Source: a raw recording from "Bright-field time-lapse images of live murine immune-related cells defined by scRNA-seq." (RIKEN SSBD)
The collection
Single live mouse cells were filmed in bright field (Nikon Ti2-E, 20x objective), then isolated by an automated cell picker and profiled by single-cell RNA sequencing, which gave each cell its type. One set covers three cell lines; the other, which includes this movie, covers primary peripheral blood mononuclear cells (CD4+ T, CD8+ T and B cells).

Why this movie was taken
It is one recording of many, made so that a live cell's appearance over time can be paired with its sequenced identity. It was not chosen for any event and may be uneventful. The cell is a primary CD4+ T cell; no treatment, stimulus or control is recorded, and medium, temperature and substrate are unknown. Greyscale transmitted light, one focal plane, no reporter: brightness is optical contrast and depends on focus. 30 frames, 1 min apart, 0 to 29 min. The field is a 32 x 32 µm crop, enlarged 4x (0.08 µm per pixel as shown; original 0.32), with fixed contrast and no frames dropped or averaged. The crop appears to be re-centred on the cell in each frame (inferred), so travel across the dish cannot be read.
Question for this movie: what do the cell's outline, size and internal contrast look like over 29 min, and do they change?

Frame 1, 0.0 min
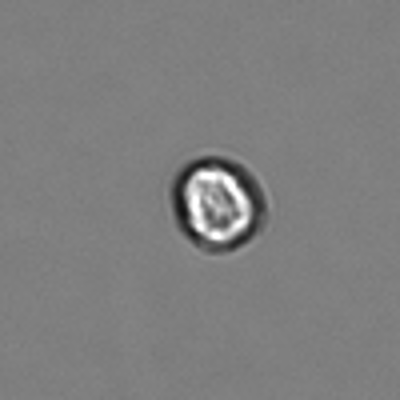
This cell is a primary mouse CD4+ T cell, a helper lymphocyte that normally circulates in blood and lymph and scans antigen-presenting cells with its T cell receptor. In the resting state, such a cell is known to be mostly nucleus, packed with condensed chromatin and wrapped in a thin shell of cytoplasm. Tension in its actin cortex draws it toward a sphere [PMC10225623], while short microvilli help organise its receptors [PMC8006438]. Chemokines or firm adhesion can polarise it within minutes into a crawling shape with a leading edge and a uropod, whereas growth after activation takes many hours. The recording therefore tests how steady the outline, size and internal contrast of one live cell are over half an hour, before sequencing identifies it.

At the start the cell is compact, slightly oval and alone, about 7.4 by 8.4 µm including its dark optical rim, which fits a small, unactivated lymphocyte. Its edge is closed, with no lamellipodium or uropod, so it is not visibly polarised or dying; one flank is only slightly fuller and paler. The mottled interior probably reflects clumped chromatin and perhaps some organelles, but without a nuclear marker the nuclear boundary cannot be placed; the bright inner ring is largely refraction by a rounded cell and depends on focus. Its slight elongation could be mild cortical asymmetry or simply its orientation.

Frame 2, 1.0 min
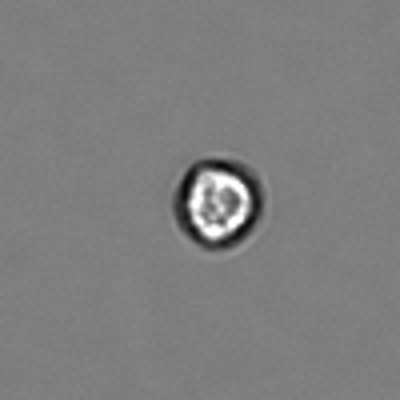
The cell has changed its projected shape within one minute while staying compact. The mild oval is now rounder, about 7–7.5 µm across, with a faintly angular corner on one side, and the outline is still closed, without a lamellipodium, uropod or bleb. The interior has changed more than the edge: its single mottled centre now reads as two darker patches divided by a brighter band.

Two explanations fit. A loosely attached lymphocyte may have rolled or tilted, presenting a different face of its nucleus and organelles. Alternatively, cortical actomyosin may have slightly reshaped the cell, carrying the deformable nucleus with it. Rolling would explain the outline and interior changing together, but one plane cannot decide. Chromatin reorganisation is unlikely to be the main cause at this speed, and the two patches are not evidence of a divided nucleus. The slightly smaller footprint does not establish volume loss, since orientation and focus also alter it.

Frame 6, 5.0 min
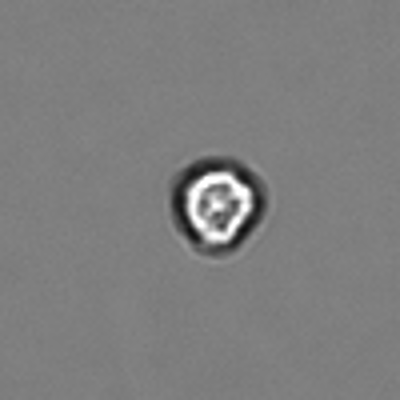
The CD4+ T cell keeps changing shape mildly without polarising. Over these four minutes its outline goes from an oblique oval with a small pale pocket on one flank at 2 min, to nearly round as that pocket disappears, then to a slightly angular form that now tapers at one end, with no steady trend or lasting axis. A rigid oval cell rolling could alternate between oval and round, but the shifting corners and shallow flattened stretches of edge make some active cortical deformation more likely. Local differences in actomyosin tension are a plausible cause; rolling may still contribute.

The two dark interior patches seen earlier do not persist. They give way to a changing mottle, then to patches around a bright centre, which supports a shifting view of the clumped nucleus rather than separate lobes. The bright centre may partly be the rounded cell focusing light.

At the tapered end, the rim is paler over a low, broad bulge, perhaps a little cytoplasm pushed outward or lying at another height. It is too slight to call a uropod or bleb. The footprint, about 8 µm across, covers roughly a tenth more area than at 1 min but is close to its starting value, so this does not establish growth or swelling.

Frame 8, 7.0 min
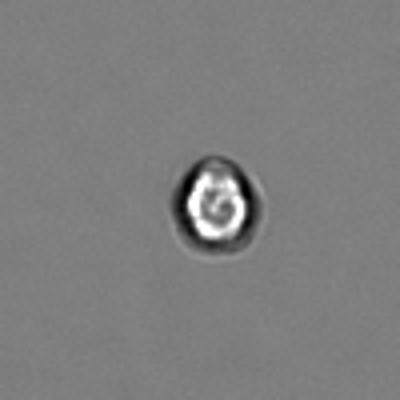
The T cell is now deforming its surface more clearly, reaching its most asymmetric shape so far. At 6 min the taper seen earlier has rounded off and the pale rim lies farther around the edge. By 7 min the cell is pear-shaped, narrowing at the opposite end. It is still about 8 µm long but slightly narrower, near 7 µm, which does not establish a change in volume.

From 5 to 6 min the bright centre and surrounding dark patches stay recognisable while the outline changes. That favours cortical deformation over whole-cell rolling for that step. By 7 min the interior has rearranged too, so some tilting or nuclear displacement remains possible.

The narrow end carries a small, smooth cap where the bright ring is interrupted, probably thinner cytoplasm beyond the nucleus. Actomyosin tension along the flanks could push cytoplasm there, or actin could be starting a blunt protrusion. A reversal of the taper within two minutes argues against a stable front–rear axis, and the cap is not yet evidence of crawling.

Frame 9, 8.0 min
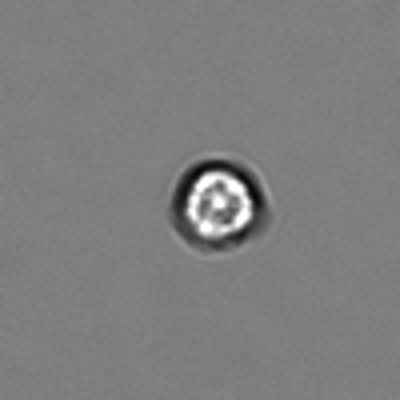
The T cell has lost its narrow cap within a minute and returned to a rounder form, so that cap was a transient deformation rather than the start of a lasting leading edge. The formerly narrow end is now broadly curved, with a thick dark rim and an unbroken bright ring. The cell is about half a micrometre shorter along its old long axis and wider across it, roughly 7.5 by 8 µm. That exchange suggests redistribution of its contents more than growth.

A low, pale corner now projects from one flank, with a fainter one opposite. Cytoplasm has probably shifted there as cortical actomyosin tension rose at the cap and eased elsewhere. However, the interior has also rearranged, with dark patches now surrounding a strong bright centre, so the cell may instead have tilted, turning the cap out of profile. The bright centre fits a rounder cell focusing light and need not be a new structure. The deformation still has no stable axis.

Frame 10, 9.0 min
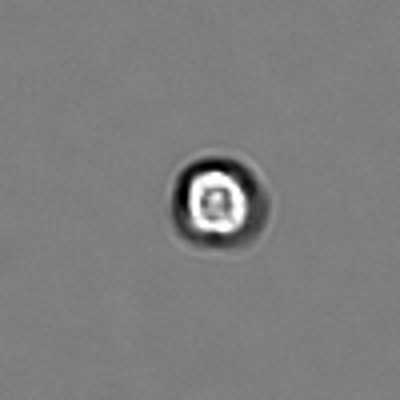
The T cell has smoothed its angular outline, spreading the pale corner on one flank into a broad, low bulge while the fainter corner opposite has disappeared. The bulge stays on roughly the same flank as the corner, so this is probably the same pocket of cytoplasm relaxing into a wider curve as cortical tension evens out. A slight roll that turns the corner toward the viewer could look similar. It has no thin, advancing edge, so it is not a lamellipodium.

The overall footprint is nearly unchanged, at about 8.2 by 7.4 µm, but the bright ring has thickened, narrowed by about half a micrometre and now sits off-centre, away from the bulge. Its displacement fits a nucleus lying eccentrically beside displaced cytoplasm. The thicker ring and smaller, softer mottled centre could instead come from a rounder cell or a small focus shift, so they do not show that the nucleus has shrunk or its chromatin condensed.

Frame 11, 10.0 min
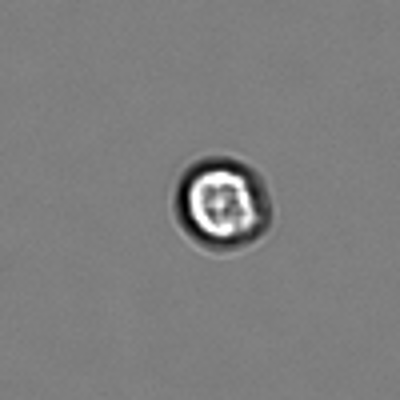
The T cell's denser contents have moved into its side bulge, while the surface over the bulge has hardly moved. The broad pale flank seen at 9 min has narrowed to a smaller pocket, yet the outer edge there stands about as far out as before. The pale zone has therefore probably narrowed because the nucleus-filled body shifted toward it, more than because the cortex pulled the bulge back. A small roll could also move the pocket and the contents together.

The bright ring has widened by roughly 0.6 µm toward the bulge, where it forms a blunt corner and weakens beside it. The cell remains mildly oval along the line of the pocket, about 8.4 by 7.5 µm, so the contents have shifted without measurable growth. The mottled centre is larger again, with several dark patches around a bright spot. This quick reversal strengthens the view that its smaller look at 9 min came from shape, tilt or focus rather than nuclear shrinkage. No leading edge has formed.

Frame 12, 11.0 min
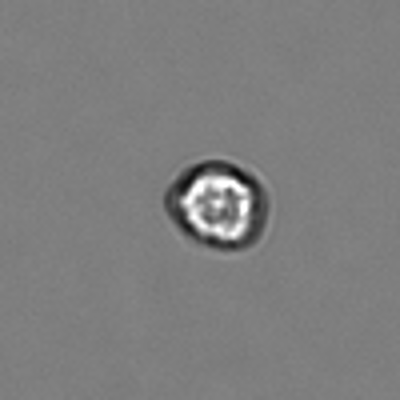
The T cell has pushed out a new blunt corner on the side opposite its existing bulge, so a second part of the surface is now deformed. The cell is about 8.6 by 7.1 µm, against roughly 8.4 by 7.5 µm a minute ago. It has lengthened slightly while narrowing, with an unchanged projected area, so it need not have gained volume.

The corner holds a pale pocket of probably thin cytoplasm, and the bright ring points toward it, as if the denser contents are being drawn or squeezed that way. Uneven cortical actomyosin tension could do this. The older pocket has meanwhile spread into a smooth, pale flank, suggesting cytoplasm now lies at both ends. The bright centre with dark patches around it remains recognisable, although the patches have rearranged, so rolling alone is less likely but some tilt is possible.

The ring is thinner and more broken, which fits a less rounded cell or a focus shift. The corner is not yet a leading edge.

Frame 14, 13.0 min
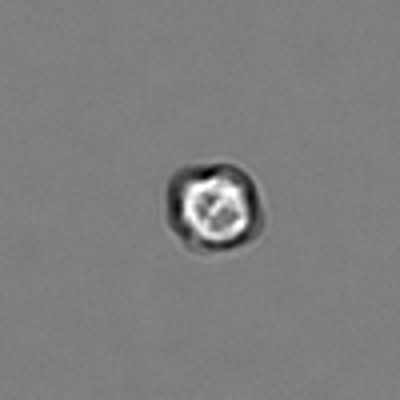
The T cell first relaxes, then deforms at several places at once, so its outline has not settled on a front and rear. By 12 min it has drawn in the blunt corner and become less elongated, about 8.1 by 7.3 µm, with an even dark rim and a strong bright ring. One minute later it is lobed: a flattened stretch with a dark spot in its rim separates two rounded shoulders, and two low, pale bulges stand out on the far side from it.

Actomyosin could be pulling inward at the flattened stretch, where the bright ring is also indented, while cytoplasm moves into softer regions. However, the outer edge there is straight rather than clearly hollow, so the apparent dent is mostly internal contrast, and a faceted cell turned to another angle could look similar. The pale bulges are probably thin cytoplasm; small blebs or blunt actin-driven protrusions are both possible.

The interior now shows two dark patches divided by a bright bar, much like 1 min, so this may be a recurring view of the same nucleus and organelles, through tilt or nuclear displacement. The cell is longer again, about 8.6 by 7.2 µm, but its projected area is almost unchanged, so it shows no clear growth.

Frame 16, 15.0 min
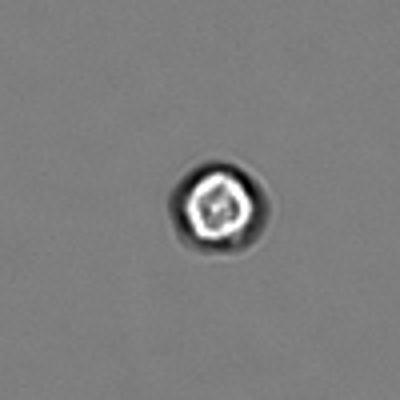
The T cell has rounded out its flattened stretch within a minute, so the lobed shape at 13 min was another brief deformation, not the start of division or a fixed waist. By 14 min that side is a smooth dome, and the two pale bulges opposite have merged into one broad pale crescent, toward which the cell lengthens to about 8.8 by 7.5 µm. The cortex has probably relaxed on the domed side while cytoplasm spread along the far side, although the cell could also have rolled.

At 15 min the cell is bluntly five-sided, with a shallow flattening between two low, pale shoulders. Tension has probably become uneven again, but no thin leading edge has formed.

The bright bar has given way to a central spot, then to several dark patches around it, as in earlier rounded phases. The thicker bright ring fits a more rounded cell or a focus shift. The footprint, now about 8.4 by 7.5 µm, has shortened while its area has hardly changed, so this is redistribution without growth.

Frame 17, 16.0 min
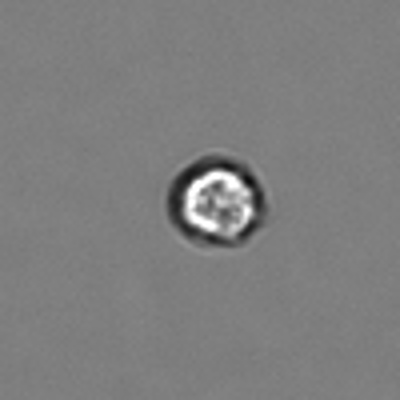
The T cell has drawn in its two pale shoulders, and its denser contents now fill more of the space beneath the surface. On the formerly shouldered side, one shoulder has become a smooth curve. Beside it, a nearly straight stretch of edge runs to a blunt corner, where the bright ring is weak and reaches close to the thin dark rim. Cytoplasm has probably been squeezed out from between nucleus and cortex there as actomyosin tension rose, while the nucleus moved toward that corner. A tilt that turned the shoulders out of profile could look similar.

A small pale point stands out on the neighbouring flank. That flank has been slightly fuller and paler than the rest since 8 min, so the point is probably part of a persistently soft or thin region. It is too slight to call a bleb or leading edge.

The bright ring is broader overall but interrupted, and the interior shows more, finer dark patches. This fits a less rounded cell or a focus shift better than chromatin change within a minute. The footprint, about 8.4 by 7.5 µm, is unchanged from 15 min.

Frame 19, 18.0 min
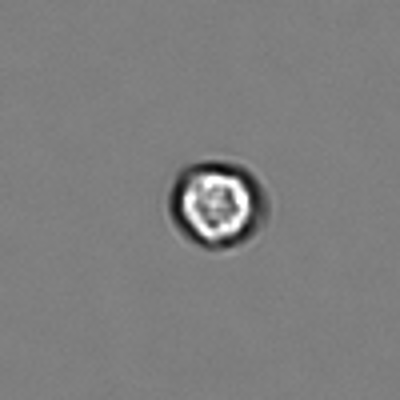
The T cell has squeezed out another short-lived cap and taken it back, while the pale pocket on its flank has lasted. By 17 min the blunt corner has rounded off and the cell narrows at nearly the opposite end. A small cap there, with a shallow notch beside it, interrupts the bright ring, as at 7 min. Cortical actomyosin probably tightened near the notch and pushed cytoplasm into the cap. By 18 min that end is broad and smooth, so no front has been established.

The small pale point on the flank at 16 min remains on that side and has widened into a low crescent. It is probably one pocket of thin cytoplasm spreading, though tilt could also broaden it.

At 17 min a bright bar again divides two dark patches, now pointing toward the cap. It could be a groove in the deformed nucleus or simply a recurring view. By 18 min it has given way to patches around a paler centre. The footprint, about 8.3 by 7.3 µm, shows no growth.

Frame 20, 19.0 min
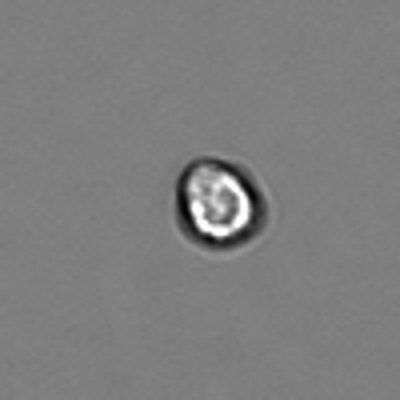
The T cell has become egg-shaped, mainly by narrowing, with its narrower rounded end on the side where the bright ring was already weakest at 18 min. It is now about 8.2 by 7.3 µm. Its flanks drew in by roughly half a micrometre while it lengthened only slightly along the new axis, as could happen if actomyosin tension along the sides pushed the contents toward a softer stretch of cortex. Tilting an already oval cell could contribute.

The narrower end differs from the smooth, pale caps at 7 and 17 min. It is filled with fine mottle right up to a thin dark rim, so it probably holds organelle-rich cytoplasm or part of the nucleus, possibly at another height. Behind it, a dark, curved patch surrounds a short bright bar, another rearranged view of the interior.

The pale flank, slightly fuller than the rest since 8 min, still lies near the broader end, making it the longest-lasting feature recently. With the narrow end only a minute old and no thin advancing edge, lasting polarity is not established.

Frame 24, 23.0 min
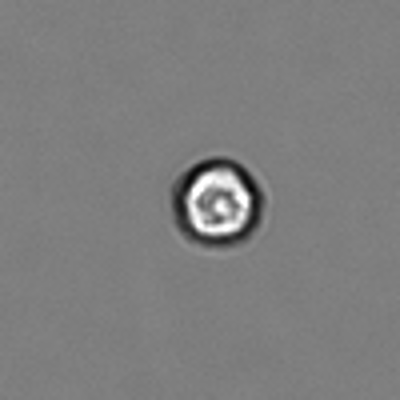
The T cell has pushed cytoplasm out at two nearly opposite ends, then rounded up, so the narrow end at 19 min did not become a lasting front. By 20 min that end had sharpened into a small knob with mottled contents, the bright ring had closed behind it, and a low pale bulge lay nearly opposite, making the cell about 8.7 by 7.2 µm. This favours organelle-rich cytoplasm over nucleus in the knob. Cortical actomyosin probably squeezed it there, as a small bleb or blunt actin-driven bulge.

At 21 min the knob was mostly drawn in, leaving a wedge-shaped gap in the ring, while a low cap appeared almost opposite. That cap was gone by 22 min, when the cell was egg-shaped again, narrowing near the earlier narrow end, and a bright bar once more divided two dark patches. The flank pocket, hardly visible in its usual place at 20 and 21 min, stood out again at 22 min.

By 23 min the cell is nearly circular, about 7.4–7.9 µm across, with an even rim, only faint flank corners and patches around a bright centre. Tension has probably evened out. The smaller footprint fits rounding or focus and does not establish volume loss.

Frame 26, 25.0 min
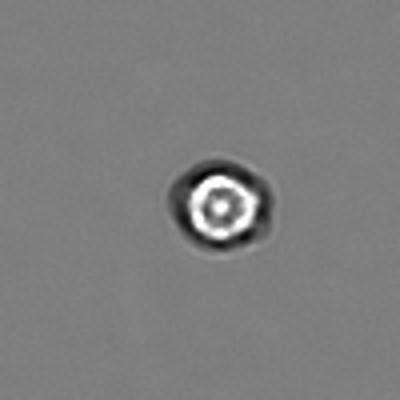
The T cell stays nearly round for one more minute, then pushes cytoplasm out on two opposite flanks, so the rounding at 23 min was only a pause. At 24 min its dark rim is still fairly even, with a faint pale flank on each side. By 25 min one flank has a broad, blunt pale bulge, and the other has a low shoulder with a smaller pale pocket beside it. They lie close to the faint corners seen at 23 min, so the same soft stretches of cortex may have yielded again to actomyosin pressure. Small blebs or blunt actin-driven bulges are both possible, but opposing bulges do not make a front and rear.

The cell is now about 8.5 by 7.4 µm, widened without visible narrowing. Spreading thin cytoplasm sideways, or flattening, could enlarge the footprint without adding volume. The bright ring, interrupted at 24 min, is closed and thick around a strong central spot. The denser body has probably rounded up between the bulges, though tilt or focus could contribute.

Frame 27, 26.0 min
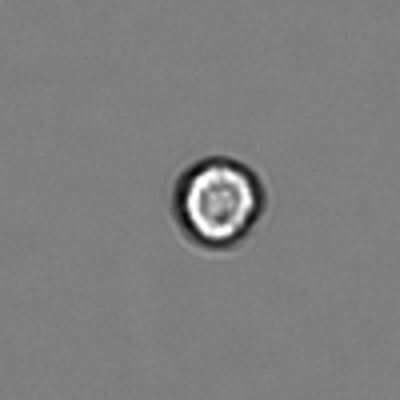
The T cell has taken back both flank bulges within a minute, so they were brief excursions of cytoplasm, not lasting spreading or protrusions. Its dark rim is again nearly even and the cell measures about 7.8 by 7.7 µm, having shortened by almost a micrometre across the bulges while its other dimension rose only slightly. This reversal argues against growth at 25 min. Cortical actomyosin probably tightened over the softer flanks and returned their cytoplasm to the body, although a tilt hiding both bulges could contribute.

The bright ring has become oval, lengthening by about half a micrometre at right angles to the old bulges, with a small nick at one end. The denser contents may be redistributing beneath a rounder surface. The strong central spot has given way to pale, fine mottle with one dark patch. Because it vanished as the outline rounded, the spot is not a simple readout of cell roundness, as earlier notes suggested; internal shape, tilt or focus must also matter.

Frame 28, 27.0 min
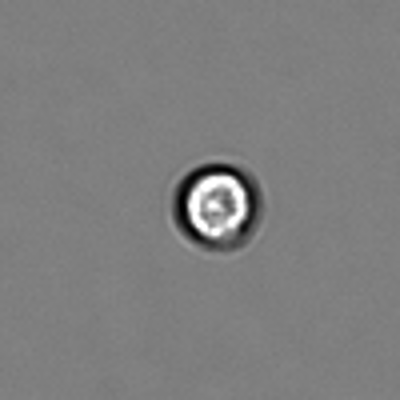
The T cell has shifted its contents to one side, leaving a pale pocket of cytoplasm under an otherwise smooth, rounded surface. At this pocket the bright ring opens, almost opposite the small nick of 26 min, which has closed. Beside the gap, the dark rim runs inside a faint grey crescent that continues along the neighbouring flank. The crescent is therefore probably thin cytoplasm spread outside the denser, nucleus-filled body. Actomyosin tension elsewhere could have squeezed it into a softer stretch of cortex, as a shallow bleb or blunt bulge. A tilt exposing an eccentric nucleus could look similar, and there is no thin leading edge.

The footprint has fallen by about 6% in area, to 7.4 by 7.3 µm, the smallest so far, and the ring has narrowed by about half a micrometre both ways and become thicker and rounder. The dark rim is also at its darkest, so rounding up or a focus shift explains the smaller size better than volume loss. A bright off-centre spot has returned beside a large dark patch. Tilt or focus could explain this too, so nuclear shrinkage is not shown.

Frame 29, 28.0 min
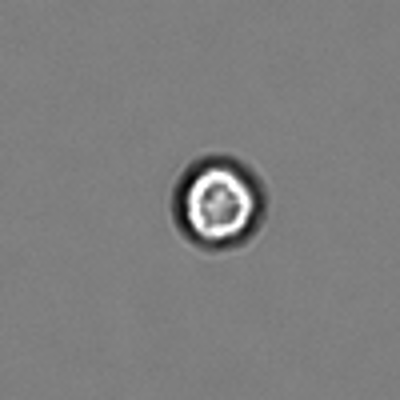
The T cell has drawn in its pale pocket, and its denser contents have spread back toward that side. The bright ring has closed where it opened at 27 min. It now points bluntly toward the neighbouring flank, where only a small, faint grey shoulder remains of the crescent. Rising actomyosin tension probably returned the cytoplasm to the body, although a tilt could hide the pocket. The outline is gently angular, with straighter stretches and no leading edge.

The footprint has grown by about 14% in area, to roughly 7.9 µm across, and the ring has widened by nearly half a micrometre both ways. Because the dark rim also looks broader and softer, slight flattening or a focus change explains this better than swelling within a minute. The bright spot has faded into a diffuse pale centre surrounded by dark patches. The rewidened ring supports the view that its narrowing at 27 min was not nuclear shrinkage.

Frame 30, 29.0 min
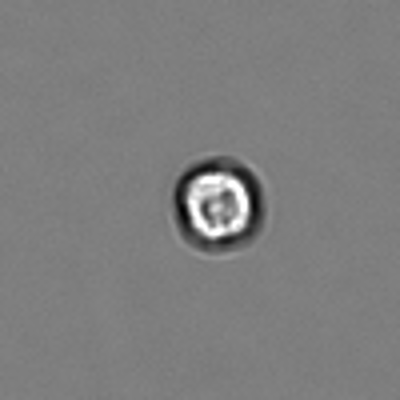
The T cell ends the recording still reshaping, with thin cytoplasm probably gathered at two nearly opposite ends. The faint shoulder of 28 min has gone. In its place, a small pale cap lies over one end and a broader grey crescent lies outside the dark rim at the other. The cell has narrowed by about 0.3 µm across its flanks, to 7.6 µm, while its length stays near 7.8 µm. Actomyosin tension along the flanks could have squeezed cytoplasm toward both ends, but so small a change could equally be tilt or focus, and neither end has a thin leading edge.

Inside, the dark patches have moved away from the small cap and flank a bright spot, while the bright ring beside the cap has become broad and finely layered. The nucleus may have shifted or tilted, though focus contributes.

Over 29 min the cell repeatedly changed shape and recovered near its starting size, without sustained growth, lasting polarity, division or visible signs of death. This suggests an active cortex, but the cause of the restlessness remains unknown.

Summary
A resting CD4+ T cell is known to be mostly nucleus inside a thin shell of cytoplasm, drawn toward a sphere by tension in its actin cortex [PMC10225623]. When cortical tension becomes uneven, cytoplasm can shift into softer stretches and return as tension evens out. This movie fits that picture, although actomyosin was not labelled.

The cell began as a mild oval (0 min), then changed shape and recovered repeatedly. A cap formed at 7 min and was gone by 8 min. One flank bulged from 8 min, and its denser contents moved into the bulge at 10 min. A blunt corner appeared opposite at 11 min, and a lobed outline at 13 min was a smooth dome on its flattened side by 14 min. Further changes were a five-sided outline (15 min), another cap (17 min), a small knob (20 min) and opposite flank bulges (25 min) that were withdrawn by 26 min. The cell ended compact, with thin pockets at two ends (29 min). It showed no lasting front, sustained growth, division or visible sign of death.

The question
The movie answers this partly. The outline clearly changes: it is closed and compact throughout, but alternates between oval, rounded, angular and bulged within minutes, and its pattern of bulges at one minute hardly predicts the next. A B cell filmed the same way varied in outline only about a third as much. Projected size, including the optical rim, is mostly 7.2–8.4 µm, with the long axis reaching 8.6–8.8 µm at 11, 14, 20 and 25 min. Projected area fluctuates between about 43 and 49 µm² without a trend, partly following focus. Internal contrast also changes, from mottle (0 min) to a small centre within a thick ring (9 min), a strong central spot (25 min) and dark patches beside a spot (29 min). The steadily round B cell changed inside just as readily, so these patterns need not report deformation. One unlabelled plane cannot separate nuclear movement from tilt or focus, or measure volume. Crawling cannot be judged because the crop probably follows the cell.

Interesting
1. The cell makes and loses small bulges within about a minute, without settling on a front. This could be weak blebbing or failed attempts at polarity; in cultured T cells, partial loss of Arp3 lowers cortical tension and promotes blebbing [PMC7028084]. I am moderately sure that the surface deforms, because the knob at 20 min is local, and from 5 to 6 min the outline changed while the interior stayed recognisable. Rolling of a lumpy cell is not excluded. Faster imaging with F-actin and membrane markers, with and without myosin or Arp2/3 inhibition, would test it.

2. Some stretches of surface may yield repeatedly: one flank stood out in every frame from 8 to 19 min, faded at 20–21 min and returned at 22 and 25 min. Weak cortex or an eccentric nucleus could explain this, and it argues against constant tumbling. Confidence is low, because uneven illumination gives the round B cell a weaker bias on the same side. A surface landmark plus nuclear and cortical labels in 3D would show whether the site persists.

3. A bright bar between two dark patches recurred at 1, 13, 17 and 22 min. It could be a nuclear groove seen from certain angles, but similar bars came and went in the round B cell, so a general optical effect is at least as likely. Confidence is low; a live DNA dye with z-stacks would decide.

